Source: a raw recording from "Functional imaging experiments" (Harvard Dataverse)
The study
Two-photon imaging of one mushroom body output neuron type per fly (MBON03, MBON04 or MBON22) in 27 tethered Drosophila, single- or group-housed, each recorded in five 5-min trials. Trial labels refer to before, during and after a second, freely moving fly; some flies never received one.

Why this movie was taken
It is epoch 5 of 5 (2 h after epoch 3) from an adult female inferred from its label to be single-housed and never given a second fly. The fly is head-fixed on an air-supported ball; walking is not shown and there is no timed stimulus. The fly's epoch 1 is its control. Neurites of MBON22 (MBON-calyx) express GCaMP6s and tdTomato. Three panels show one field: top, GCaMP6s (green, calcium); middle, GCaMP6s dF/F, black (0 or less) through purple and orange to pale yellow (1.5 or more), F0 being each pixel's 20th percentile, with dim pixels damped; bottom, tdTomato (magenta, calcium-insensitive). Single plane, 0.386 µm/pixel, orientation unknown; 300 frames, 1.00 s apart, each averaging 8 raw frames, aligned and smoothed. Focal drift, deformation and bleaching are uncorrected; changes shared with tdTomato may not be calcium. The authors excluded the first minute from analysis.

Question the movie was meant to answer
Does calcium in MBON22 neurites change during this trial without a second fly, and if so when and where?

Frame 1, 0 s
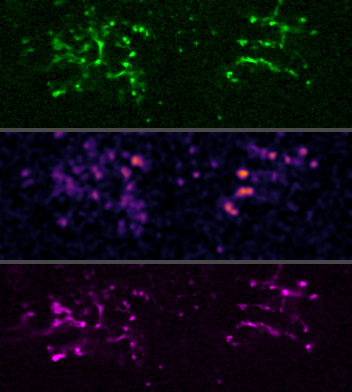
MBON22 is a mushroom body output neuron, and the filmed neurites are thin processes studded with swellings. They form two separate arbors, which could belong to the two hemispheres or to two parts of one neuron; the plane's orientation is unknown. In the fly, Kenyon cells are cholinergic and excite MBONs. MBON22 is known to spread dendrites in the main calyx, the posterior pedunculus and the ventral lateral horn (PMC4273437), and Kenyon cells receive odour input in the calyx. Depolarisation and synaptic input let calcium in, and GCaMP6s reports this slowly, over about a second, while tdTomato marks the neurite itself. The trial asks whether this calcium changes spontaneously, or with unseen walking or internal state, in a fly that never meets another.

At the start, dF/F appears uneven. GCaMP6s is furthest above its own low level (dF/F near 1) in a few swellings and a short neurite stretch on the side of one arbor facing the other, and in one swelling of the opposite arbor; most other branches are modestly raised. The same sites carry about twice their usual tdTomato for this trial, so more of each lies in the plane, and position explains much of the pattern. Some calcium may be added, and the start of laser scanning can also lift GCaMP6s. One frame shows no timing, and it falls within the minute the authors excluded.

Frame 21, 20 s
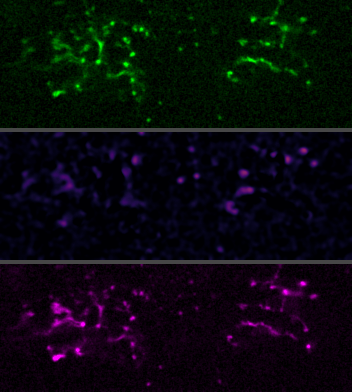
MBON22 is being carried repeatedly through the imaged plane, and its overall GCaMP6s sinks at the same time. dF/F surges in the same sites of both arbors near 4, 10-11 and 17 s, reaching the top of the scale (1.5 or more) in the swellings facing the other arbor, and falls back within two or three seconds each time. tdTomato surges in step: in one of those swellings it doubles from its level between surges, several outer swellings strengthen, and the stem fades by about half. Calcium cannot change tdTomato, so these surges, about 6-7 s apart, are mainly brain movement, although a small calcium share is not excluded.

Beneath them, GCaMP6s falls by nearly a fifth in both arbors between 0 and 20 s, while tdTomato falls less, by about 6% in the denser arbor and 13% in the sparser one. Waning calcium could do this, but settling after laser onset or faster GCaMP6s bleaching would look the same, and the whole decline lies in the excluded minute.

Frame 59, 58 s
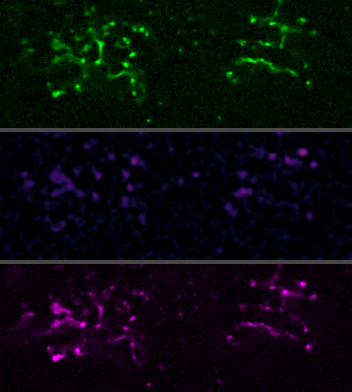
MBON22 keeps being displaced by the brain about every six seconds, which accounts for nearly all its strong dF/F here. In the sparser arbor, the swellings and short neurite stretch facing the other arbor, plus a cluster of outer swellings, flash near 25, 32, 38, 45 and 51 s and more weakly at 57 s. Each flash is over in two or three seconds, reaching dF/F 1.5 near 38 s and close to it at 45 s, with low values in between. tdTomato in the same swellings rises with every flash while the stem and outer long neurite fade, so different tissue has entered the plane. The opposite arbor follows more weakly, and most of the long, bright neurite beside the strongest sites stays near its own F0.

A smaller, different change may be calcium. Around 46-48 s GCaMP6s in both arbors stands roughly 5-9% above what the tissue position predicts, with tdTomato as expected. Shared input, perhaps from Kenyon cells, could lift both arbors together, but this too lies within the excluded minute.

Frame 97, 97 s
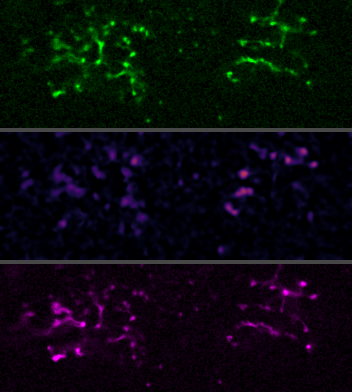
The most dramatic apparent calcium event in MBON22 so far is largely brain movement. At 71 s dF/F saturates in swellings of the sparser arbor, but tdTomato also reaches two to three times its usual level there, while in the denser arbor a prominent neurite fades in both channels. Different pieces of the neuron therefore entered and left the plane. This is the largest of a continuing series of shifts, near 62, 71, 77, 83, 91 and 97 s, each lasting a second or a few. The moderate dF/F in the same swellings at 77, 83 and 97 s comes with stronger tdTomato than at 90 s, so these values too mark tissue position.

A smaller calcium component is plausible elsewhere. Near 67 and 77 s GCaMP6s in both arbors stands about 4-5% above the level expected from tissue position, with tdTomato steady. Fluctuating Kenyon cell input could produce this, and it falls in the analysed period, but it is close to the limit of what the two channels can separate.

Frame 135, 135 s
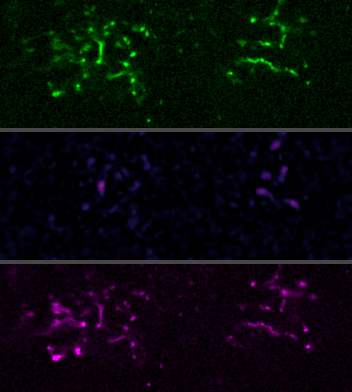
MBON22's resting position in the plane changes over this interval, while its calcium may dip slightly. The brief shifts continue, at 101, 107, 113, 119, 124 and 133 s, and dF/F flashes in the sparser arbor's inner and outer swellings each time, most strongly at 124 s (about 1). Between them a different set of neurites is modestly raised from about 114 s: a short upright stretch in the denser arbor, and stem and long-neurite segments in the sparser one. The stem and outer long neurite are crisper in tdTomato and the earlier swellings fainter, so this exchange of sites fits a slow drift of the imaged plane better than calcium moving between branches. The denser arbor's outer branches also dim between 97 and 135 s, but their tdTomato falls as much, by about a quarter.

The better calcium evidence is small and shared. Around 112 and 119 s GCaMP6s in both arbors lies about 5% below the level expected from position, after standing a little above it near 97 s, with tdTomato on its expected course. Waning Kenyon cell input could explain this, though it shows no cause.

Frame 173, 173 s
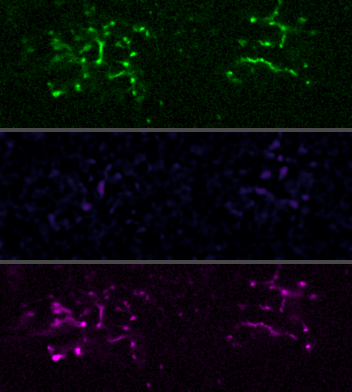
MBON22 is displaced repeatedly in this interval, and between two of the shifts its calcium may rise briefly. dF/F flashes in the sparser arbor's inner and outer swellings at 141, 150, 156 and 162 s, more faintly at 146 s, reaching about 1 at 141 and 156 s. Each time tdTomato strengthens in the outer swellings, the stem fades, and the denser arbor's upright neurite weakens in both channels. Within a second or two the stem, long neurite and upright neurite are sharp again with modest dF/F. The plane therefore has a preferred resting position, which the brain keeps leaving and regaining.

From 151 to 154 s, just after one shift, GCaMP6s rises by roughly 5-8% across the bright neurites of both arbors compared with similar positions at other times, while tdTomato there stays within about 1%. This is a better calcium candidate than any of the large flashes, and shared Kenyon cell input could drive it. At 173 s dF/F is lower and the outer swellings are already stronger in tdTomato, so the brain is beginning another shift.

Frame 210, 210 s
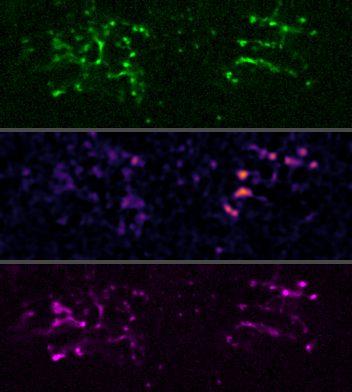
MBON22 shows two shared GCaMP6s rises that are good calcium candidates, set among larger dF/F flashes caused by movement. From about 184 to 191 s and again from 202 to 207 s, GCaMP6s in the bright neurites of both arbors rises by about 4-8% compared with similar tissue positions at other times, and is near its expected level at 197-199 s. tdTomato differs by only 2-3% or less, though faint background also rises slightly, so the true change may be nearer 4-6%. Fluctuating Kenyon cell input could drive this; the movie shows no input.

The flashes come at 174, 180-182, 194, 201 and 210 s, when the sparser arbor's inner swellings and the inner end of its long neurite light up (dF/F about 1 at 210 s). Each time some outer swellings gain tdTomato, the stem and outer long neurite fade, and the denser arbor's upright neurite weakens. The denser arbor's faint, spread-out elevation at 210 s also has a matching rise in tdTomato, so it is tissue entering the plane rather than calcium.

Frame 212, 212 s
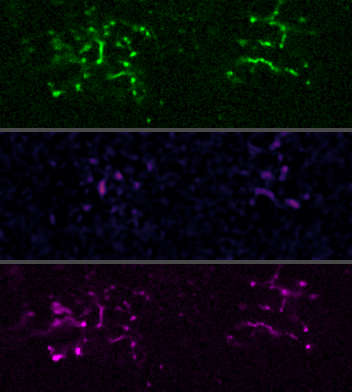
MBON22 is carried back to its resting position here, and no separate calcium fall is visible. Within the first second dF/F in the sparser arbor's inner swellings falls from about 1 to roughly 0.65, and the same swellings and the outer ones lose about a tenth to a quarter of their tdTomato. The faint elevation across the denser arbor goes the same way: by 212 s GCaMP6s there has dropped by about a third and tdTomato by more than a quarter. Loss of calcium would dim GCaMP6s alone, so tissue leaving the plane explains the change.

By 212 s the outer long neurite and the upper stem are crisp in both channels, several outer swellings have faded in both, and the denser arbor's upright neurite is straighter. The modest dF/F now in these neurites therefore more likely reflects refocusing than new calcium entry.

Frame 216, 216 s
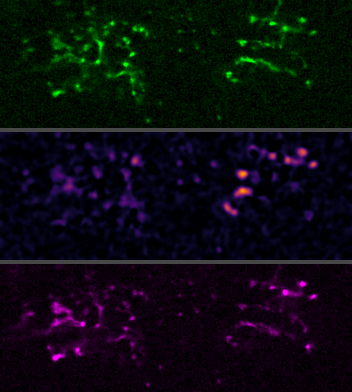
MBON22 holds its resting position until 214 s, then the brain moves abruptly to the displaced one. Between 214 and 215 s, dF/F rises in the sparser arbor's inner swellings, the inner end of its long neurite and several outer swellings. tdTomato shows the cause: those outer swellings strengthen, the upper stem and outer long neurite fade, and small neurite profiles between the arbors appear in both channels.

By 216 s the inner swellings climb further, to a little above 1, and the denser arbor's faint, spread-out elevation grows. The movement is still under way: tdTomato in the inner swellings, the inner long neurite and the outer swellings also climbs further from 215 to 216 s while the stem fades more. In the denser arbor's elevated branches GCaMP6s gains about half from 214 to 216 s and tdTomato gains nearly as much. A slow calcium rise is therefore not needed to explain this event, although one of a few per cent could hide within it.

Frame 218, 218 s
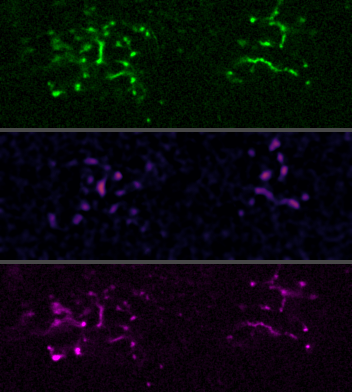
MBON22 is carried back to its resting position, and the apparent calcium surge of 216 s goes with it. By 217 s dF/F in the sparser arbor's inner swellings has dropped from above 1 to near F0, faster than GCaMP6s normally clears after calcium falls. Several outer swellings fade in tdTomato, while the upper stem and outer long neurite reappear.

By 218 s dF/F rises modestly, to about 0.6, in the stem, the long neurite and the denser arbor's upright neurite, which have sharpened in both channels, so refocusing explains most of it.

The denser arbor's faint elevation follows the same rule. Its branches lose about a quarter of their GCaMP6s by 217 s and the same share of their tdTomato, so those branches have left the plane and need no change in Kenyon cell input.

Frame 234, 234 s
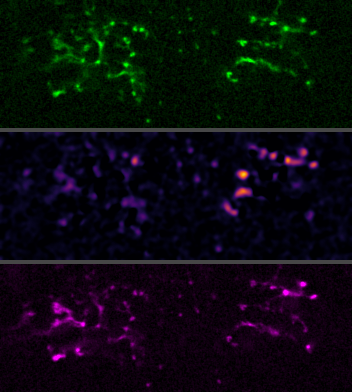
MBON22 shows no calcium rise here; two further brain shifts, at 227 and 234 s, produce the bright moments. At 226 s dF/F eases in the stem and long neurite as their tdTomato weakens and the outer swellings gain, so this dip is the start of the shift that peaks a second later, not reduced input. By 231 s the resting pattern is back. At 234 s the sparser arbor's inner swellings and the inner end of its long neurite reach dF/F about 1 or more, but the same tissue is rearranged in tdTomato: several outer swellings strengthen, the stem fades, the long neurite blurs outward, and small profiles reappear between the arbors. Swellings whose tdTomato barely changes, such as the brightest in the denser arbor, stay near F0, which argues against a strong neuron-wide calcium rise. The denser arbor's faint elevation also returns with a matching tdTomato gain of almost half.

Underneath, GCaMP6s in both arbors slips from slightly above its position-matched level at 218 s to about 3% below it by 232 s. Slightly less shared input could do this, but the change is very small.

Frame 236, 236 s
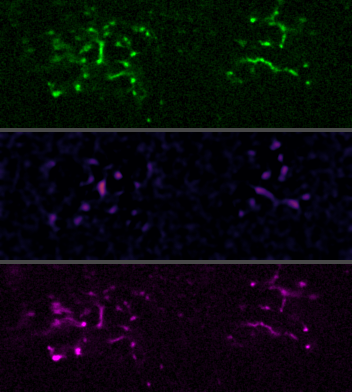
MBON22 is moving back through an intermediate position to its resting one. At 235 s both sets of landmarks are partly present in tdTomato: the stem is reappearing while the outer swellings are still somewhat strong. By 236 s the stem, long neurite and denser arbor's upright neurite are sharp in both channels, so refocusing explains most of their modest dF/F, about 0.4 to 0.6.

The collapse at 235 s is explained by the same movement. The sparser arbor's outer swellings drop from near 0.8 to about 0.3 while their tdTomato falls by a third to a half, and its inner swellings lose about half of theirs. The denser arbor's faint elevation fades by about a quarter in GCaMP6s and by nearly as much in tdTomato. A sharp calcium pulse at 234 s is therefore not needed. GCaMP6s in both arbors is in fact about 5% below its position-matched level here, so calcium is if anything slightly low.

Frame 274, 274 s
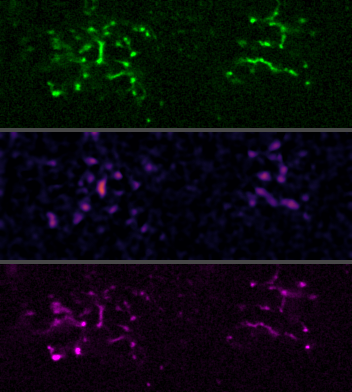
MBON22 probably ends this interval with a real, small calcium rise. At about 273 s GCaMP6s increases in many bright neurites of both arbors, standing roughly 5% above its position-matched level by 274 s, while tdTomato stays on its expected course. It follows immediately on a brain shift, but other shifts bring no such rise. Shared Kenyon cell input could raise calcium this way, as could any input reaching both arbors. At the start of the interval GCaMP6s is about 5% below expectation, and it recovers to its usual level by about 247 s.

The larger dF/F changes are again movement. The stem, long neurite and upright neurite are sharp and modestly raised at 242, 255, 261 and 268 s, but the brain leaves this resting position near 239, 244, 249, 253, 266 and 271 s. At 266 and 271 s the sparser arbor's inner swellings brighten (dF/F about 0.6-0.7 at 266 s) with stronger tdTomato in the outer swellings. At 249 s the displacement is only partial, and a faint, diffuse elevation covers the denser arbor as the resting sites fade.

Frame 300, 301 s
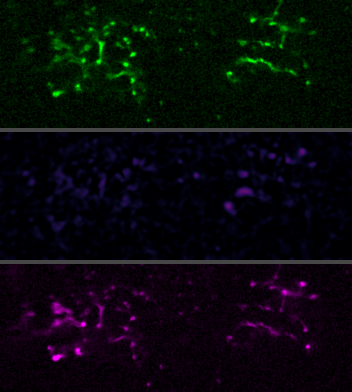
MBON22's small shared rise outlasts the previous frame and then fades. Until about 279 s GCaMP6s in the bright neurites of both arbors stays roughly 5-8% above the level seen at similar tissue positions, while their tdTomato is unchanged within about 1%; by 281-284 s it is back to its usual level. A rise of several seconds with decay over a few more suits GCaMP6s, so modest shared calcium entry is probable, although its source is not shown. The denser arbor's upright neurite keeps dF/F near 0.9 at 284 and 292 s without this shared excess, so that site mainly reports plane position.

Brain shifts continue near 283, 288 and 295 s. At 288 s the resting pattern weakens and a faint, diffuse elevation spreads over the denser arbor, then the pattern returns almost unchanged. At 295 s the displacement is full: the sparser arbor's inner swellings reach about 0.8, the outer swellings strengthen in tdTomato and the stem fades. At 301 s another partial shift has begun, with the inner swellings at about 0.3-0.4, the stem fainter in tdTomato, and small profiles appearing between the arbors.

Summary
MBON22 is known to spread dendrites in the calyx, the posterior pedunculus and the ventral lateral horn (PMC4273437), where it can sample Kenyon cells. Excitatory input would let calcium into its neurites, which GCaMP6s reports over about a second, while tdTomato marks the neurites. Here two processes overlap. The brain shifts briefly and repeatedly, about 44 times in the trial and typically every 5-8 s, and each shift carries different pieces of the two arbors through the plane for a second or a few. Much smaller GCaMP6s fluctuations run beneath, shared by both arbors.

In the displaced position the sparser arbor's inner and outer swellings dominate dF/F (for example 4, 11, 17, 38, 71, 124, 156, 210, 216, 234 and 295 s). In the resting position, reached by slow drift at about 114 s, the stem, long neurite and the denser arbor's upright neurite are sharp and modestly raised. Before that the resting plane lay closer to the displaced one. GCaMP6s also fell by nearly a fifth in the first 20 s, more than tdTomato did, within the minute the authors excluded.

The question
MBON22 shows no large calcium rise in this trial, but it probably shows small ones. Every strong dF/F flash comes with a tdTomato rearrangement and is mainly movement. The denser arbor's faint elevation at 210, 216 and 234 s is no exception, since its tdTomato changes nearly as much as its GCaMP6s. Once tissue position is accounted for, GCaMP6s still rises by roughly 5-8% at about 151-154, 184-191, 202-207 and 273-279 s, and dips by about 5% near 112, 119 and 238 s. These changes occur in both arbors together (correlation 0.87), while tdTomato varies by only 1-1.5%. Shared calcium fluctuation is the simplest reading; imperfectly matched focus or a change in GCaMP6s detection remains possible. In the same fly's epochs 1, 3 and 4 the same kind of shared fluctuation is larger (about 4-5% against 3%, standard deviation), so nothing here suggests that calcium activity grew over the session. One fly cannot show what lacking a second fly does.

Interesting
First, the brain shifts are nearly rhythmic and return to the same places. The same fly makes similar abrupt shifts two hours... earlier epochs too, most clearly in the trial one hour before this one. In another preparation, flies walking on a ball moved the brain by only about 1.3 µm on average, and the proboscis was glued to limit muscle-driven motion (PMC8846588). Proboscis, gut or haemolymph pumping is therefore a reasonable guess here, as is posture. Confidence is high in the shifts and low in their cause; simultaneous behaviour video and volumetric imaging would test it.

Second, the small shared rises start together in both arbors and last several seconds. A common source such as Kenyon cell input or arousal is possible. Some begin just after a shift (151, 202 and 273 s), but averaged over all shifts in the analysed period there is no consistent rise. Confidence is moderate that they are calcium; volumetric imaging, a calcium-insensitive GFP control and silencing Kenyon cells would test this.

Third, GCaMP6s settles over the first 20 s in both arbors. Waning activity, scan onset and faster GCaMP6s bleaching all fit. Confidence in a calcium cause is low; scanning before the recording starts would separate these.

